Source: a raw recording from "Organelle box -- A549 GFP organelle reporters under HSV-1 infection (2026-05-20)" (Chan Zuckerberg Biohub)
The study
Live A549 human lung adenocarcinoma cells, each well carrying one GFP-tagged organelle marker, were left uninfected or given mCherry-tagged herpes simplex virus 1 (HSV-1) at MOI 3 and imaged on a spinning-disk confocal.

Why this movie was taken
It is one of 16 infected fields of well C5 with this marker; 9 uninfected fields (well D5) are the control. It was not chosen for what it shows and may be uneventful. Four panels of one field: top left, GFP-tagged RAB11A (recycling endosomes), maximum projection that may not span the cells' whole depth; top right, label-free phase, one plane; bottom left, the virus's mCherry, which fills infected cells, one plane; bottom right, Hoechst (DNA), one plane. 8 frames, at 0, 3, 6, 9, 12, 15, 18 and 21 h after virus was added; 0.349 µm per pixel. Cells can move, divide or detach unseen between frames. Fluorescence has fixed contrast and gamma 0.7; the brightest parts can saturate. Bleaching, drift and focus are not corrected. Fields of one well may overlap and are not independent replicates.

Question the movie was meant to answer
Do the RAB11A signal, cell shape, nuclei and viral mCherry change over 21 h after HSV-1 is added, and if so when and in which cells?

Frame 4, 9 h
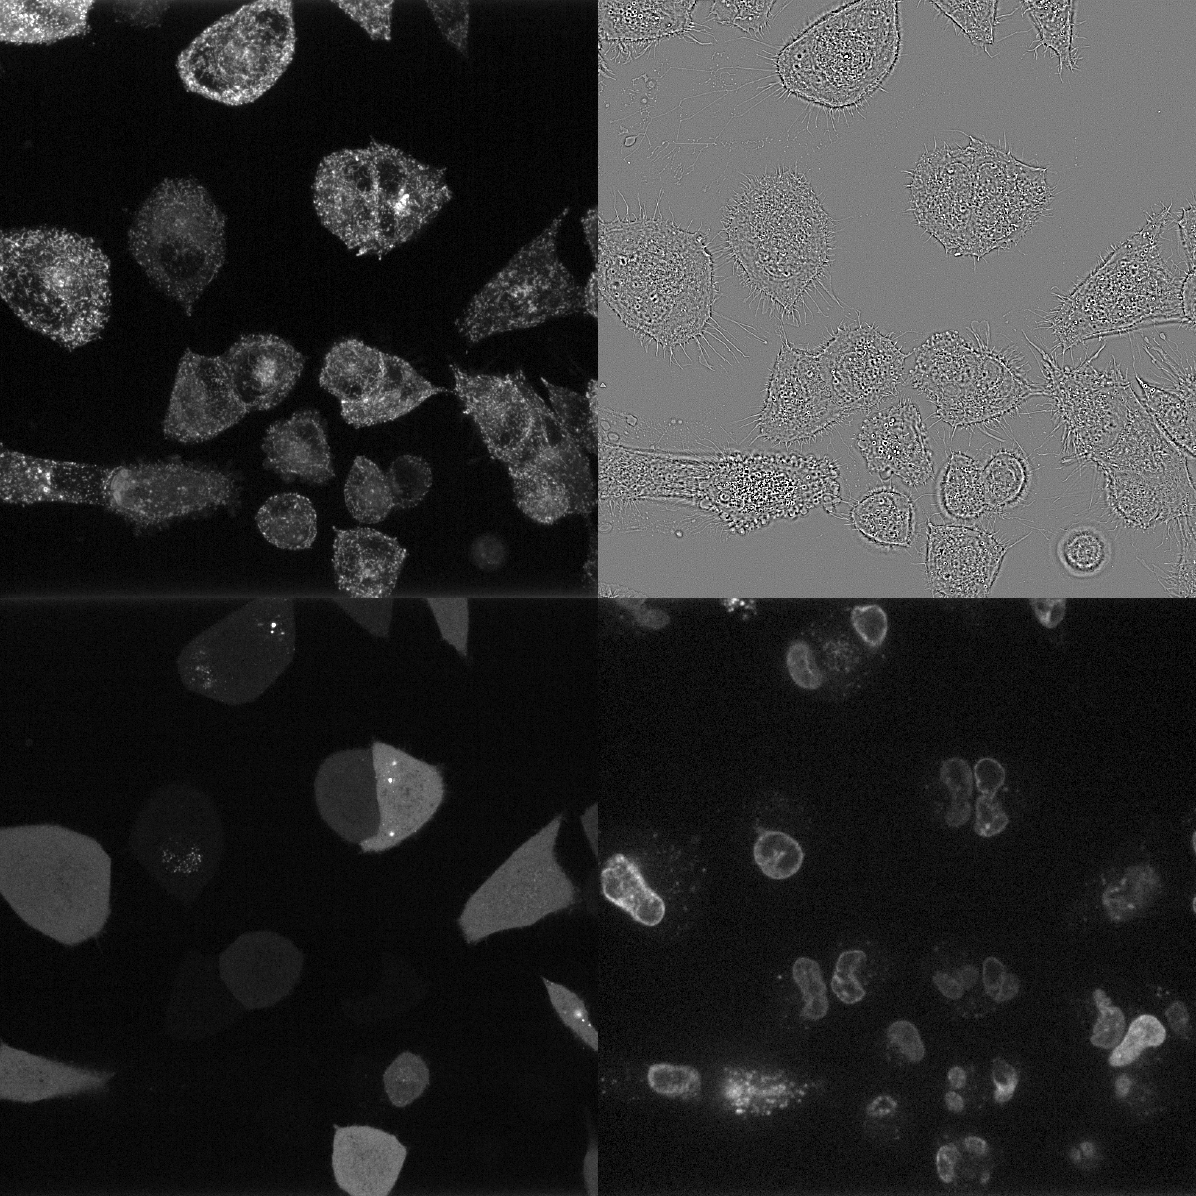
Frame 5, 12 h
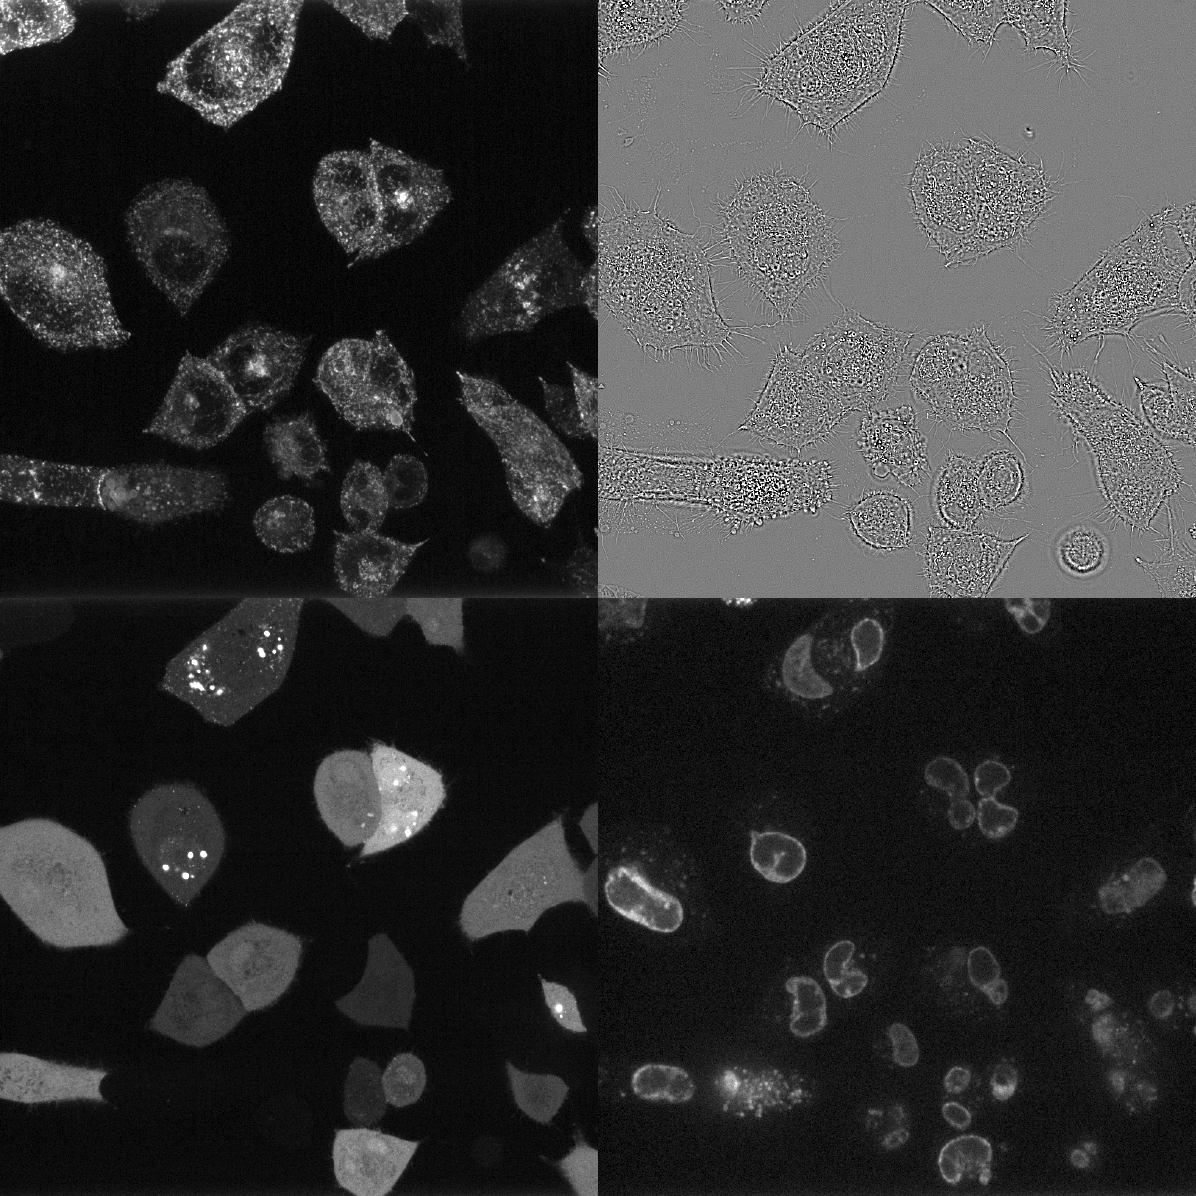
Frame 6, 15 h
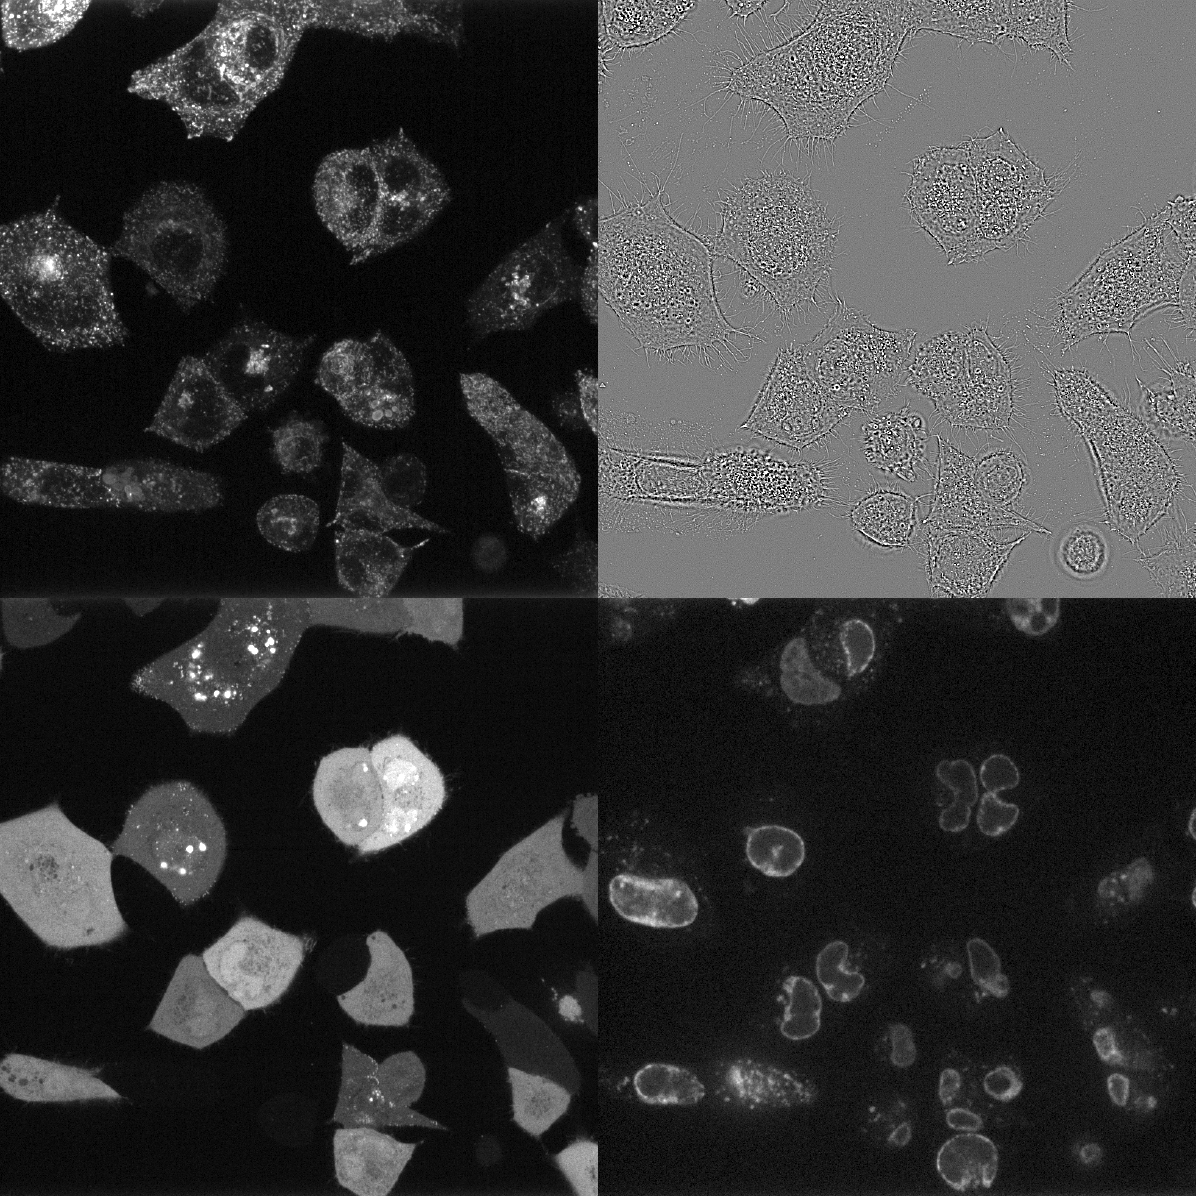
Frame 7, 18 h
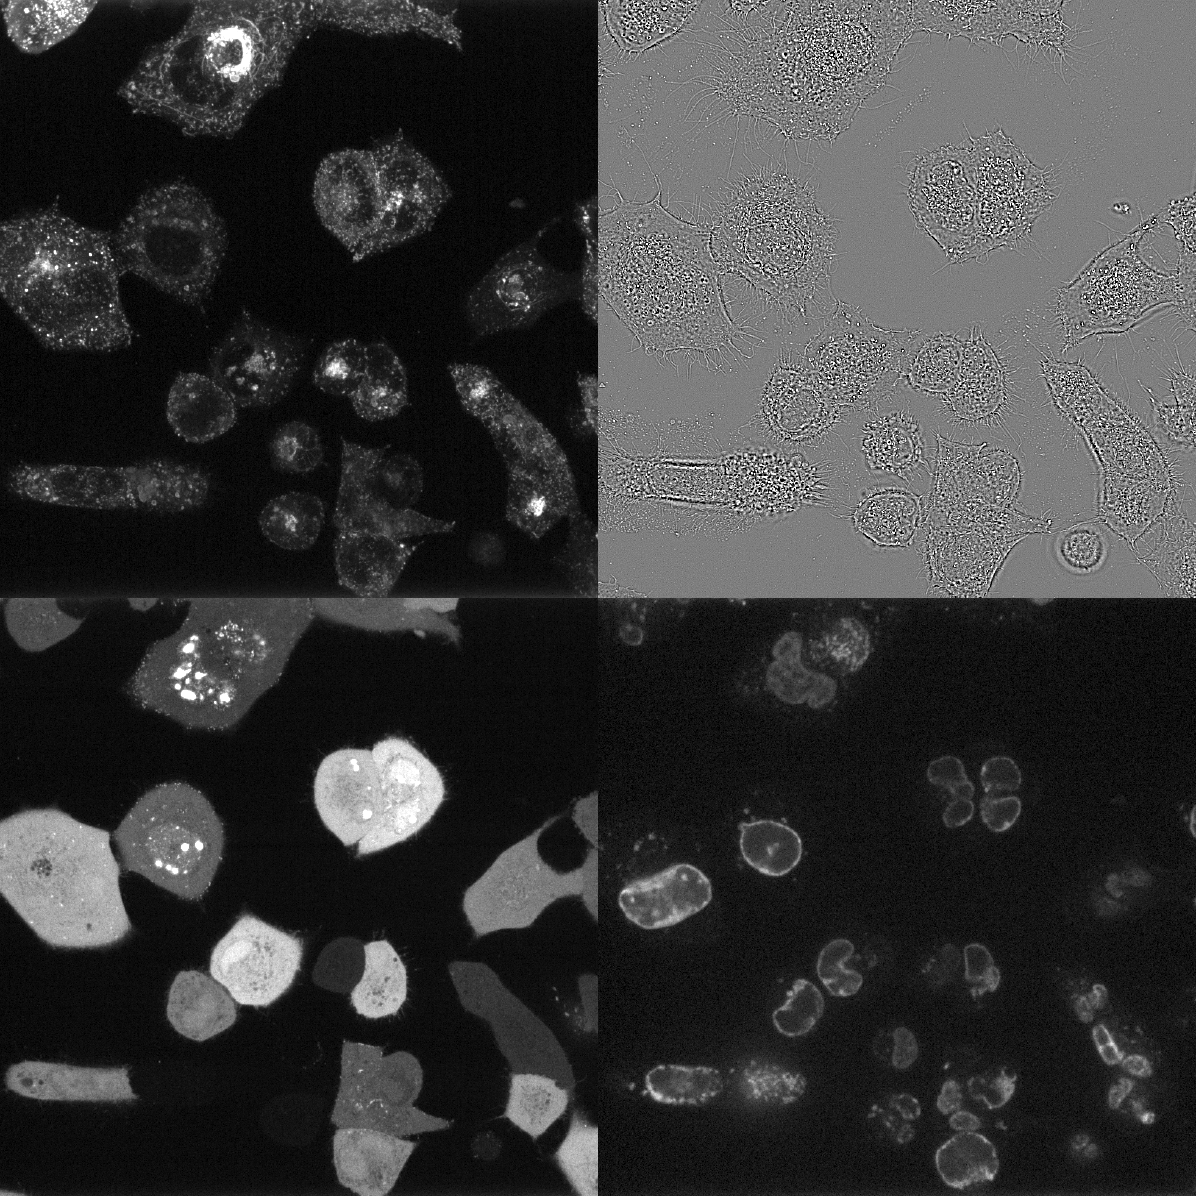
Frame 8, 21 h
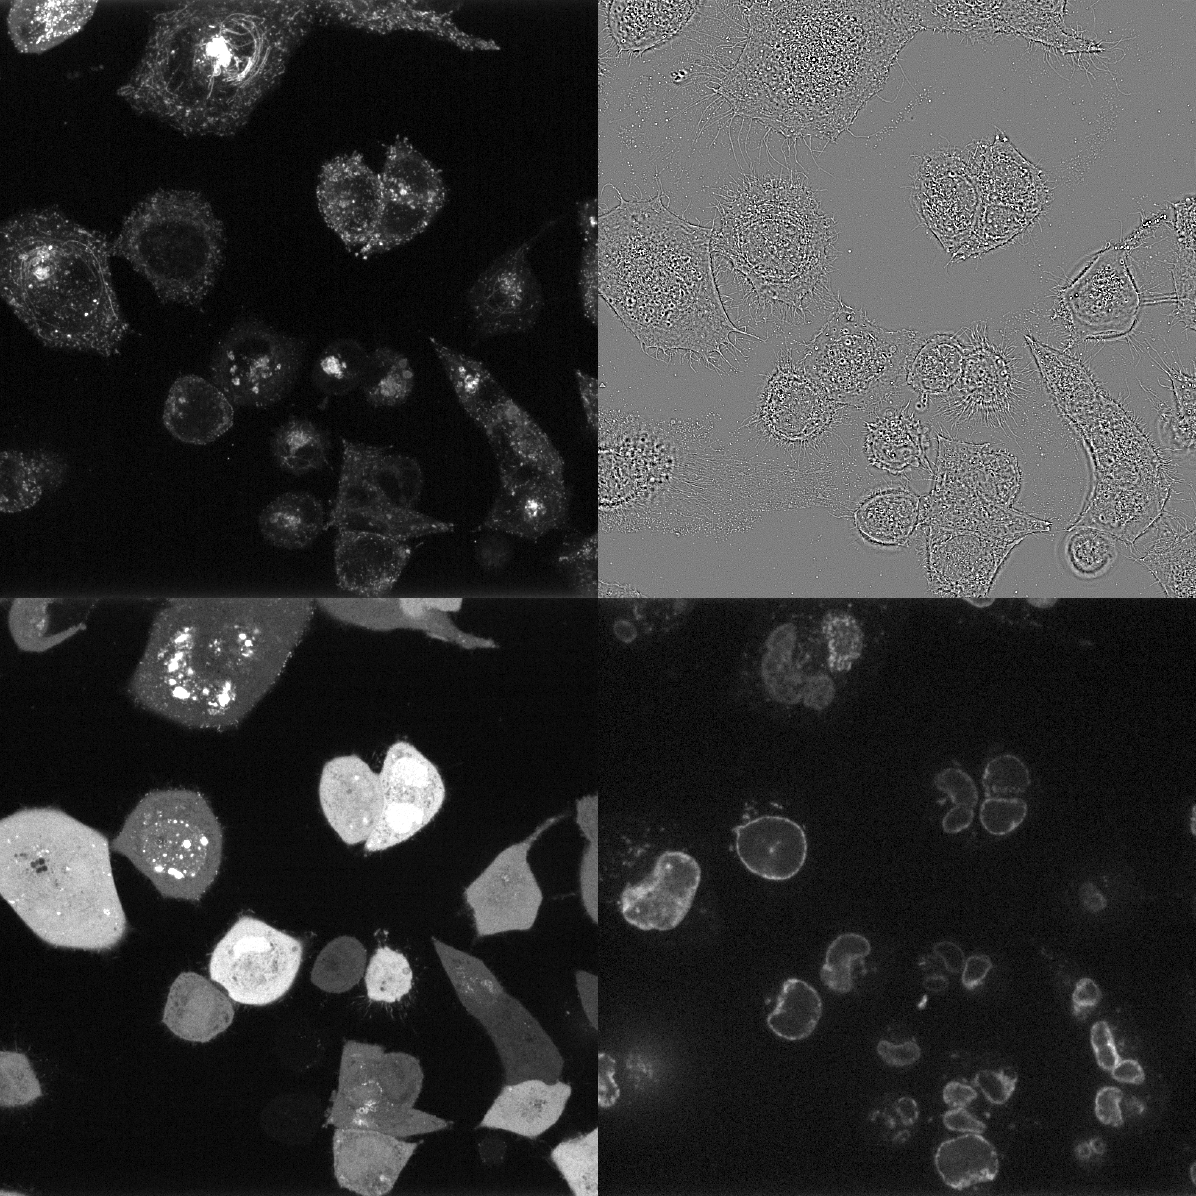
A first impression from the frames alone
Diffuse viral mCherry and nuclear mCherry spots are uncoupled between cells. The upper and oval cells form very bright nuclear spots while their diffuse mCherry stays modest through 21 h. The left cell becomes far brighter but never develops comparable nuclear spots, gaining only fine specks late. This persists for at least 9 h, so a simple delay between identical programmes does not explain it well. The construct is not stated. If mCherry is fused to a structural protein, cells may differ in how much is incorporated into capsids. If it is a free reporter, the puncta themselves need explaining. Abortive or assembly-defective infection in the left cell is a further guess.

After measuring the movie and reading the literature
Viral red signal: spots or haze, cell by cell
In one well of herpes-infected lung cells, some nuclei gathered the virus's red signal into bright spots while others, including 14 of 42 bright tracked nuclei, showed none in the plane imaged, so overall redness only weakly predicted spots; why is unknown.

The observation holds; its cause is untested. From 9 h the oval cell's mCherry is a cloud of tiny foci inside its nucleus while the rest of the cell is nearly dark; by 12 h there are a few bright foci. The upper cell does likewise and its diffuse signal reaches only about 0.15. The left cell climbs from 0.135 at 9 h to 0.64 at 21 h with nuclear spot signal of at most 0.002.

Across four infected fields of one well, 14 of 42 bright tracked nuclei never score a spot, while 17 of 35 dim ones do. Yet 28 of the 42 bright ones do too, and diffuse and spot signal correlate weakly and positively (0.17-0.37). 'Weakly coupled' is therefore fairer than 'uncoupled'. A no-spot floor with a broad tail describes the cells better than two clean classes. Over 12-21 h, 35 of 49 tracks keep one state and 11 turn positive. Two uninfected fields show no spot pixel.

Could the imaging produce it? mCherry is one slice, not a projection or average. Spots added to 19 bright spot-free nuclei were found in all 19, so brightness does not hide in-plane spots, but spots above or below the slice could be missed. Saturation understates spots. The 3 h gaps hide the order of events, and the fixed threshold favours bright nuclei.

What are the spots? A tagged viral protein that assembles or aggregates, perhaps VP26, is my best inference; the record does not name the construct. VP26 fusions make nuclear aggregates in some HSV-1-infected cells. Against a simple version, foci at onset were seen in only 16 of 41 tracks that ended with spots.

Why do cells differ? Variation among cells infected by one virus is my first choice, at about 40%. A stock of fused and unfused genomes would also give spotted, smooth and mixed cells, as a two-virus design did in pseudorabies work; neighbours are not significantly alike (p=0.08 and 0.16), which neither supports nor excludes it. Delay explains the converting cells and perhaps dim spot-free ones. The left nucleus has an infected-type chromatin rim, which argues against early abortion there, but only 5 of 19 bright spot-free nuclei at 15 and at 18 h, and 0 of 15 at 21 h, do, so abortive or assembly-defective infection stays open for the others.

Nearest known work is the tagged-VP26 study PMC3432071; left as new is the live per-nucleus comparison. No source paper was found. The construct name, sequencing of the stock, full mCherry stacks and VP5/ICP8 staining would decide it.

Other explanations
Causes of the difference:
1. Mixed virus genomes (fused and unfused mCherry): 20%. For: three appearances including cells with both, as in a deliberate PRV two-virus design. Against: neighbours 14-35 µm apart are not significantly alike: 70/109 concordant pairs vs 61.9 expected, p=0.08 at 15 h; 48/83 vs 43.1, p=0.16 at 18 h. Not decisive, since most infection is primary.
2. Delay of one programme: 15%. For: 11/49 convert (final spot 0.002-0.014), and spots become commoner with time and brightness. Against: 14/42 bright tracks never score; left cell. The 13 dim never-positive tracks among the 21 do not argue against delay.
3. Abortive/assembly-defective infection: 10%. The left nucleus argues against early abortion (Hoechst rim/core 1.48, 1.49, 1.34 vs uninfected maximum 1.24 in 184; enlarges 4030 to 4553 px). But this does not extend to the class: only 5/19, 5/19 and 0/15 bright spot-free nuclei exceed 1.24 at 15, 18, 21 h, versus 9/34, 11/41 and 13/49 spot-positive, and the groups differ at 21 h (p=0.009). DNA synthesis and assembly are untested.
4. Single mCherry slice misses spots: 10%. The spike-in shows in-plane spots would be detected; it cannot exclude off-plane ones.
5. Other/unknown: 5%.
Separate question, spot identity: a free reporter partitioning into nuclear bodies or aggregating, about 25%; other about 20%.
Crosstalk or display artefact as the whole story: <3%.

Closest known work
NEAREST: PMC3432071 (opened, passages): HSV-1 FP-VP26 fusions form nuclear aggregates in a share of cells; nuclei scored none/single/grainy/aggregated over time. Differs: fixed cells, known constructs, no diffuse-versus-spot comparison in the passages read. What is left as new: counting both per live nucleus over time, in this A549 set with an unknown construct.
PMC4664988 (opened, passages): review plus PRV VP26-FP palette; 'assemblons' as dead-end aggregates; mixed plaque phenotypes in VP26-FP stocks. Different virus for the stock result; no diffuse pool measured in the passages read.
PMC3116869 (opened, passages): PRV VP26-mRFP gives nuclear then cytoplasmic puncta, a second virus's free red reporter fills cells, dual infection is marked by both kinds of reporter. Deliberate two-virus design in neurons.
PMC5161387 (opened, passages): few HSV-1 genomes start expression per cell; NLS-mCherry level is cell-specific, mostly stable, and correlates with genome number. Brightness, not spots.
PMC12153267 (opened, passages): nucleocapsid maturation starts above a late-protein threshold (Us11-Venus). Different reporter.
PMC12716837 and PMC5977239 (opened, passages): tagged-VP26 HSV; no such comparison in what was read.

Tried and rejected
- Spot threshold scaled to nuclear brightness replaced by a fixed local-contrast one, since the first hides spots in bright cells; the fixed one favours bright cells instead.
- Two tight clusters: rejected.
- Foci-first as the general order: rejected, 16/41.
- Infected-type chromatin rim as a general answer to abortive infection: rejected; holds for the left nucleus only.
- Neighbourhood clustering as support for mixed genomes: not significant.
- GFP crosstalk: rejected.
- One script crashed and was rerun. Segmentation splits lobed nuclei, merges or misses others; two '+---' tracks are possible mislinks.

